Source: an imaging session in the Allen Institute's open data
# Twelve somatostatin cells follow the picture, and one fills the gaps

Thirteen neurons in a small patch of mouse visual cortex carried the same genetic label, that of somatostatin inhibitory cells. Twelve were almost silent without something to see, and the nine most responsive tended to respond more strongly when a picture was repeated. How much they strengthened depended on the picture far more than on the cell, and a shift of the eye could change which picture a cell preferred.

The thirteenth did nearly everything the other way round. It burst on a blank screen as the pupil began to widen, was held back by pictures, and fell silent when the mouse ran. During a film it was active almost only at the moment when its neighbours were quietest.

## The circuit and the experiment

Other work has established the wiring. Somatostatin (Sst) cells in the upper layers of cortex mainly inhibit the dendrites of excitatory pyramidal cells. They receive little direct input from the thalamus and instead pool the output of surrounding pyramidal cells. These synapses facilitate, meaning that they start weak and strengthen with repeated use. Sst cells therefore respond late and favour sustained activity. They are themselves inhibited by interneurons that express vasoactive intestinal peptide (VIP). These properties are reviewed by Yavorska and Wehr (2016, Frontiers in Neural Circuits).

The cells here lay 275 µm deep in primary visual cortex, in layer 2/3, within about 320 µm of one another. They expressed the calcium indicator GCaMP6f and were imaged in one plane at 31 frames per second. Responses are given as the percentage rise in fluorescence over rest, an indirect measure of firing. The resting signal is mostly background, so percentages understate the responses of dim cells.

The mouse, a six-month-old male, had been trained to report changes in a stream of images. On this day it only watched and received no rewards. It had seen these eight natural images, called A to H here, in just one earlier session. For an hour, images flashed for 250 ms every 750 ms. Each repeated in a run of typically 11 flashes before another took over. There were 358 such changes, and 189 flashes were omitted. Five minutes of grey screen came before and after, and ten repeats of a 30-second film closed the session. The mouse ran only 5% of the time, and slowly.

## Most flashes use a small part of the cells' range

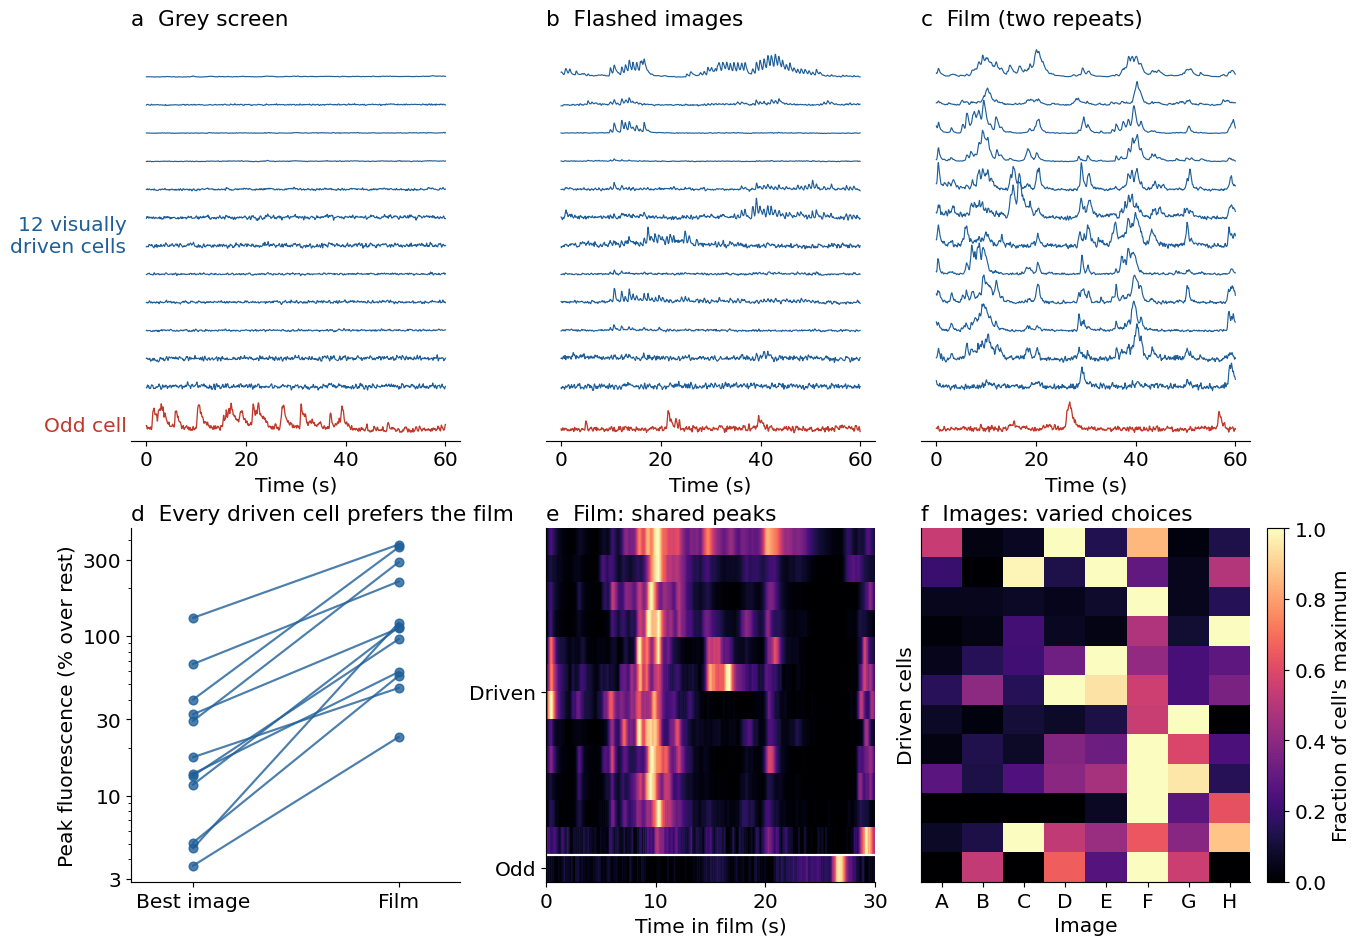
*Top: a minute of each condition, with each cell on its own scale, fixed across conditions. Bottom: peak levels (for images, in the last 20 minutes and including calcium left from earlier flashes), and each cell's average response (rows) to the film and the images.*

The twelve visually driven cells produced only 20 sizeable calcium transients between them in ten minutes of grey screen, 15 of them from one cell. That is about 0.2 per cell per minute, against 7 during the flashes and 14 during the film. Sparse single spikes could have gone unseen.

All twelve responded to the flashes, but their best average responses ranged from 1% to 69%. Nine cells exceeded 5% for at least one image, giving 27 effective pairings of cell and image on which the finer results below rest. These responses reached half height about 155 ms after image onset and peaked near 290 ms, just after the image vanished. They then decayed, with no separate response to its disappearance.

On average, the film drove every one of the twelve harder. Its peak response was a median of 6.8 times the response to the cell's best image in the last 20 minutes of flashes, with a range of 2.7 to 26. The factor was 4.9 when the peak moment was chosen on separate repeats. One cell that reached only 5% for its best image reached 121% in the film. The advantage remained in repeats without running. Occasional flashes did far better than average, and the typical cell's largest reached nearly half its largest film response.

The film also drew the cells together. Around its tenth second, all twelve briefly reached about half of their own peak or more. The average film responses of two cells had a median correlation of 0.62, whereas their image preferences correlated at only 0.18. The height of the shared peak varied three- to fourfold between repeats.

Facilitating input is one possible explanation, since a quarter-second flash may end before these synapses reach full strength. But the film also offers more scenes: the best of just eight random moments beat the best image only about threefold. Calcium accumulates during longer stimuli too. Measured as the steepest rise within a quarter of a second, the film's advantage was about fourfold in the median cell, but only 1.2-fold in the two cells most responsive to flashes. Motion, duration and content cannot be separated here, and the film came last, with the pupil wider. Even so, cells that looked nearly unresponsive to images were capable of large responses.

## A handful of inhibitory cells can identify the image

Pooling many inputs did not make these cells indiscriminate. All twelve distinguished among the images, and the typical cell responded at more than half its maximum to two of the eight. Image F was the favourite of five cells, while A and B were the favourite of none.

From a single flash, the thirteen cells together identified the image 62% of the time in held-out trials, against 12.5% by chance. Stray screen light does not explain this, since signals taken after the image had vanished still gave 56%. One randomly chosen cell gave 18%, four gave 32% and eight gave 51%. The best four alone gave 52%. The same readout barely distinguished a changed image from a repeat, scoring 0.59 on a scale where 0.5 is chance and 1 is perfect.

Each cell probably draws on its own subset of pyramidal cells, dominated by those that see a particular part of the picture. Different images would then recruit different sources of dendritic inhibition.

## Repetition strengthens responses, and the image decides how much

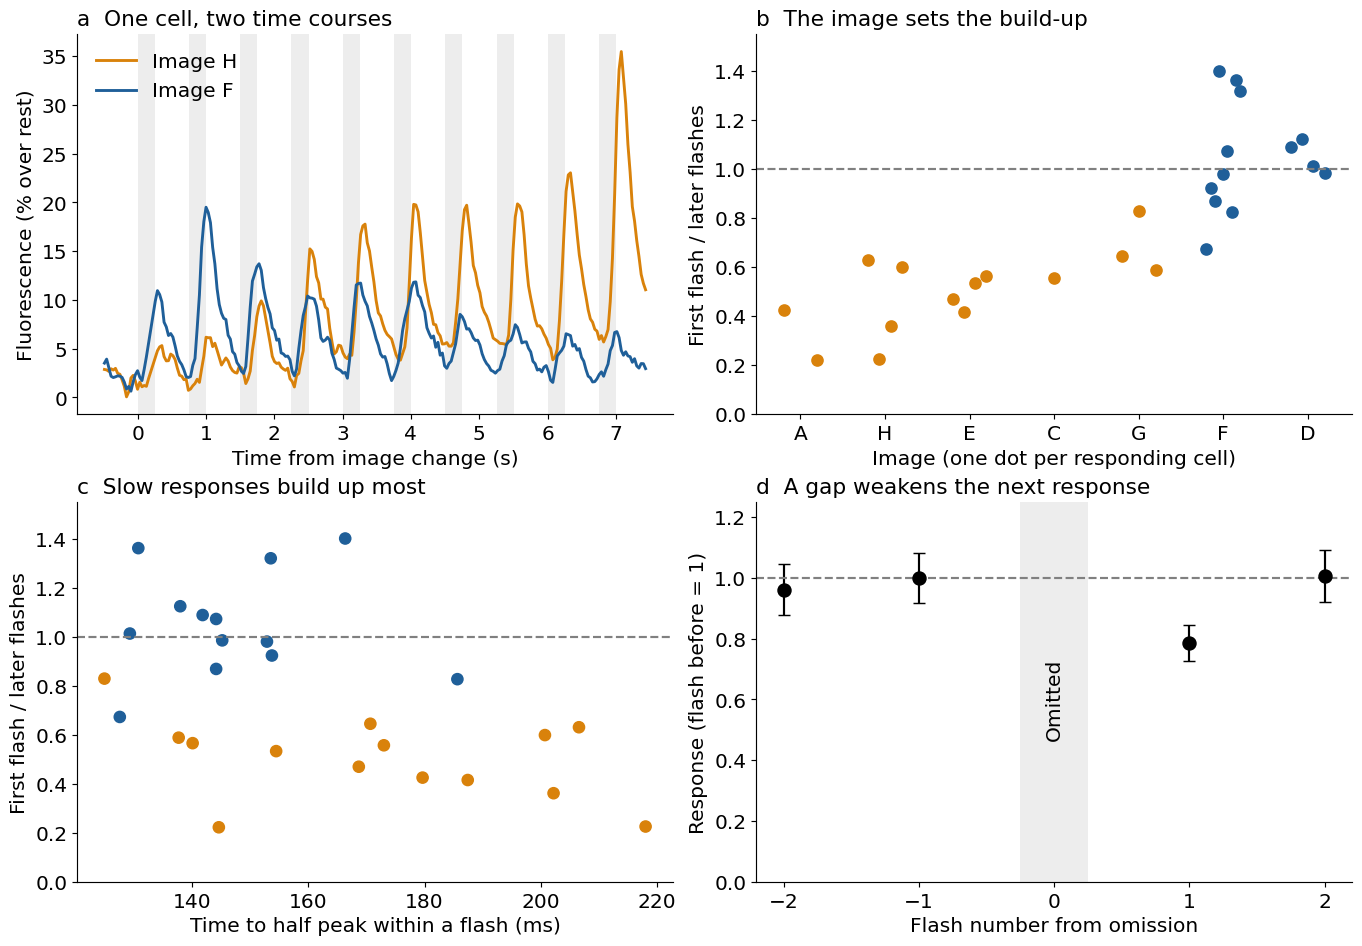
*Grey bars in the first panel mark flashes. Orange marks images whose responses build up, and blue marks the two whose responses start at their later level. Error bars are standard errors.*

Many visual neurons respond most to a new image and then adapt. These cells generally did not. The second flash of an image evoked a rise 1.41 times as large as the first (95% interval 1.26 to 1.58), and it was the larger in eight of the nine cells. The fourth to ninth flashes settled at 1.14 times the first.

That average hides two behaviours, which are clearest when the preceding image had left the cell quiet. For five images, the first flash evoked only 55% of the later response. For images D and F, it already evoked 101%. One cell showed both patterns: its response to H grew more than fourfold over several seconds, while its response to F peaked on the second flash and then faded.

The identity of the image accounted for 76% of the variation in build-up across the 27 pairings, against about a third expected by chance in cells that share trials. The identity of the cell accounted for 10%, no more than chance. A cell's build-up could be predicted from how its neighbours treated the same image in separate trials (correlation 0.64). It did not resemble that cell's own build-up to other images. Responses that rose slowly within a flash also tended to build up most across flashes (rank correlation 0.51).

Both weakening and strengthening forms of adaptation are known among interneurons in this area (Heintz and colleagues, 2022, Nature Communications). In this patch, the form was not a fixed trait of the cell. A plausible mechanism is that some images drive the local pyramidal cells hard enough to recruit Sst cells at once. Others may supply a weaker input that crosses threshold late, and only after some facilitation. This is a guess, because the pyramidal cells were not recorded.

## Recent activity primes the next response

If these cells tired with use, a rest should help them. Instead, the flash after an omission evoked only 79% of the response before the gap (95% interval 66 to 92%). Eight of the nine cells showed the drop, and on average the response had recovered one flash later. Lengthening the grey interval from 0.5 to 1.25 seconds was enough to lose part of the gain.

The priming also carried over between pictures. When the previous image had driven a cell, its first response to a new image was already 101% of the later level. When the previous image had not, it was 66%. Even when primed, however, the five images that built up started at only about 70%, while D and F overshot.

A fading trace of recent excitation, in the synapses or in the local network, would explain both effects. The indicator is a serious rival, because it can give a larger signal per spike when some calcium is left over. That could contribute to the omission effect, the carry-over and the boost on the second flash. It does not readily explain why one cell builds up for one image and fades for another at similar signal sizes.

## A shift of the eye can change a cell's favourite image

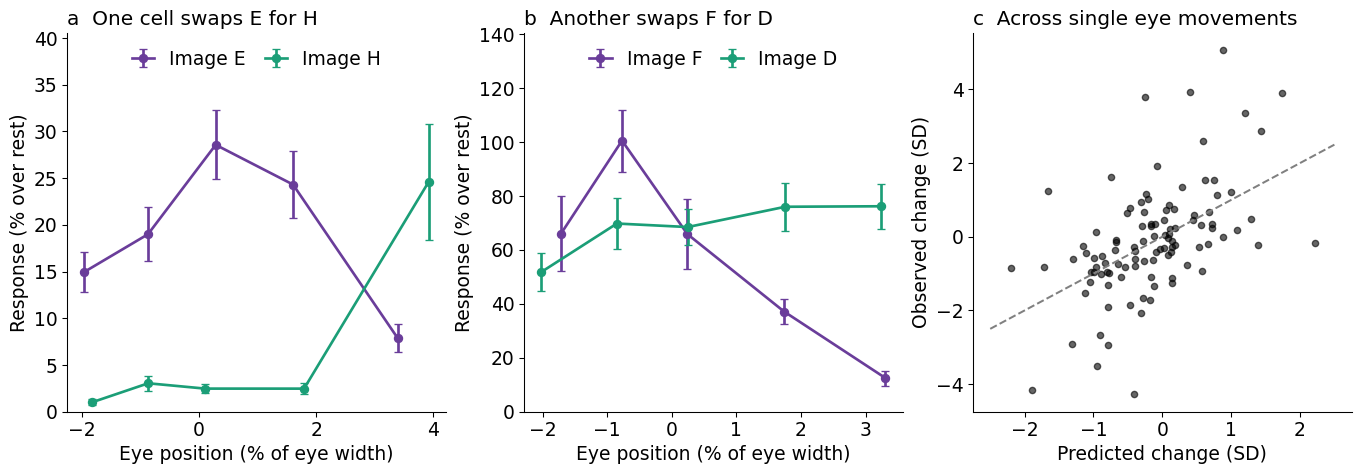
*Left and middle: two of the clearest cells, with zero marking the median eye position. Right: changes in response across eye movements, in standard deviations (SD), against the changes predicted from other runs of the same image.*

A cell could respond strongly throughout one run of an image and hardly at all during the next run of it. Part of the reason was where the mouse was looking. The eye made 63 large horizontal shifts during the hour, typically about 5% of its width, and often held the new position for many seconds.

Eye position mattered in about 20 of the 27 pairings, in eight of the nine cells. Beyond pupil size, running, brain motion, repetition and elapsed time, it explained a median of 7% of flash-to-flash variance in held-out runs, and 41% at most. Pupil size or running alone predicted nothing in the typical pairing. Most of the variability remained unexplained.

The effect was specific to the image. With the eye to one side, one cell responded at 17% to image E and 2% to image H. With the eye to the other side, it responded at 8% to E and 25% to H. Another cell's response to F fell from 85% to 12% while its response to D held up. At least three cells made the same swap of favourite in two separate halves of the data.

These changes were fast. In 28 cases the eye moved in the middle of a run, with enough flashes on either side to compare. Responses changed within about three seconds, in the direction and by roughly the amount predicted from other runs (correlation 0.53). Slow drift cannot produce that.

The simplest explanation is that an eye movement slides a different part of the picture into the region a cell pools from. A general change in excitability would not raise one response while lowering another. Although Sst cells are known for summing over space, these ones seem sensitive to where features fell. Their receptive fields were not mapped, so this remains an inference.

## One cell bursts as the pupil opens

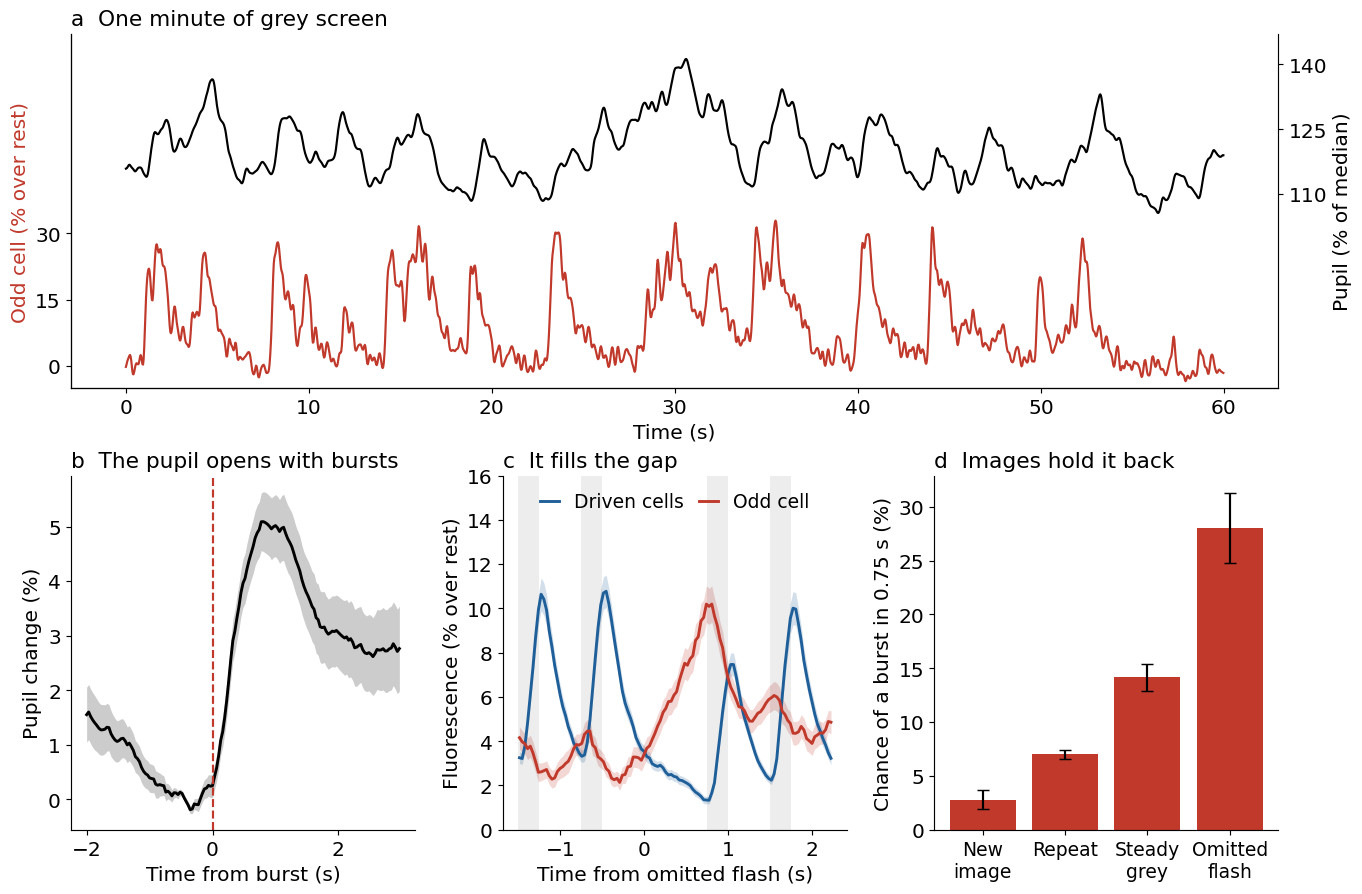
*The odd cell (red) against pupil diameter and the stimulus. Grey bars mark flashes. Bands and error bars are standard errors.*

The thirteenth cell was most active when there was nothing to see. It produced 11 bursts per minute on the grey screen, 6 during the flashes and 1.4 during the film. It was barely visible at rest and faded through the session, but still burst about eight times a minute on the grey screen before the film.

On the grey screen, 84% of its bursts were followed by a widening of the pupil, compared with 43 to 49% of arbitrary moments. The diameter grew by about 5%, and grew fastest a quarter of a second after the burst's steepest rise. The link held during the flashes too. None of the other twelve cells followed dilation in this way. Because the pupil is sluggish, the cell's lead probably reflects a shared arousal signal and does not imply that the cell moves the pupil.

Yet more arousal did not simply mean more activity. Running came with some of the widest pupils of the session, and it nearly abolished the bursts. Only one of the 472 bursts before the film fell within the 199 seconds of running, where about 22 were expected. Bursts did coincide with a tiny shift of the brain, about 0.3 µm on average, which suggests a twitch of the face or body. The cell may therefore mark brief arousals or small movements in a mouse otherwise at rest.

The bursts are unlikely to be an artefact. They rose quickly and decayed slowly, as calcium signals do, and were four times larger in the cell body than in its surroundings. Similar shifts often passed without a burst, as did the larger shaking of running.

## The same cell fills the gaps in the stimulus

Images held this cell back, and new images did so most. Its chance of bursting within one flash cycle was 2.8% after a change and 7.0% after a repeat. It was 14% over an equal stretch of steady grey, and 28% when a flash was omitted. During an omission its average signal climbed until the next image arrived, while the driven cells merely decayed. On average, omissions brought no twitch and no lasting widening of the pupil, so a general startle is an unlikely cause.

In the film, the cell burst only seven times in five minutes. Six of those bursts, on six different repeats, fell between 26.1 and 26.8 seconds into the film. The twelve driven cells reached their lowest activity at 26.4 seconds, during a five-second lull. That is a single scene, however, which might simply have excited the cell, and two shorter lulls brought no bursts.

Release from visually driven inhibition could explain these gaps, with a rebound accounting for the excess over steady grey. No prediction of the missing image is required, although one cannot be excluded. The recorded neighbours are not the obvious source of that inhibition. Their responses were no weaker than usual on flashes followed by a burst, and the image that drove them best was among the least effective at suppressing the cell.

Suppression by images and ramping during omissions are known features of VIP cells viewing familiar pictures (Garrett and colleagues, 2020, eLife). VIP cells, however, are typically activated by running. This cell may belong to a rarer Sst subtype, or it may be mislabelled, since a few percent of the cells marked in this mouse line are fast-spiking interneurons (Hu and colleagues, 2013, Frontiers in Neural Circuits). One cell cannot establish a type or its frequency.

## What this session cannot settle

Sst responses in layer 4 are known to grow as a stimulus becomes familiar over days (Hayden and colleagues, 2021, Journal of Neuroscience), and these images were still fairly new. Responses did grow in eight of nine cells, by a median factor of 1.5 between the first and last 20 minutes. But all eight also became brighter at rest, and the one cell whose response shrank became dimmer. The focal plane probably drifted, and the pupil widened by 19% as well, so the growth is not good evidence of learning. Drift does not explain the comparisons between neighbouring flashes, or the film's advantage, which also held in the two driven cells that dimmed.

Running is known to increase Sst responses to large stimuli (Dipoppa and colleagues, 2018, Neuron). Here it went with smaller responses more often than larger ones, but this mouse ran too little for that to count against the earlier work.

Within those limits, the activity of most Sst cells in this patch depended on what fell on the retina and on what had just come before. It was weaker after a pause, built up with repetition of some images, and was strongest during the film. One cell with the same label followed a different schedule, and was active when visual input let up.

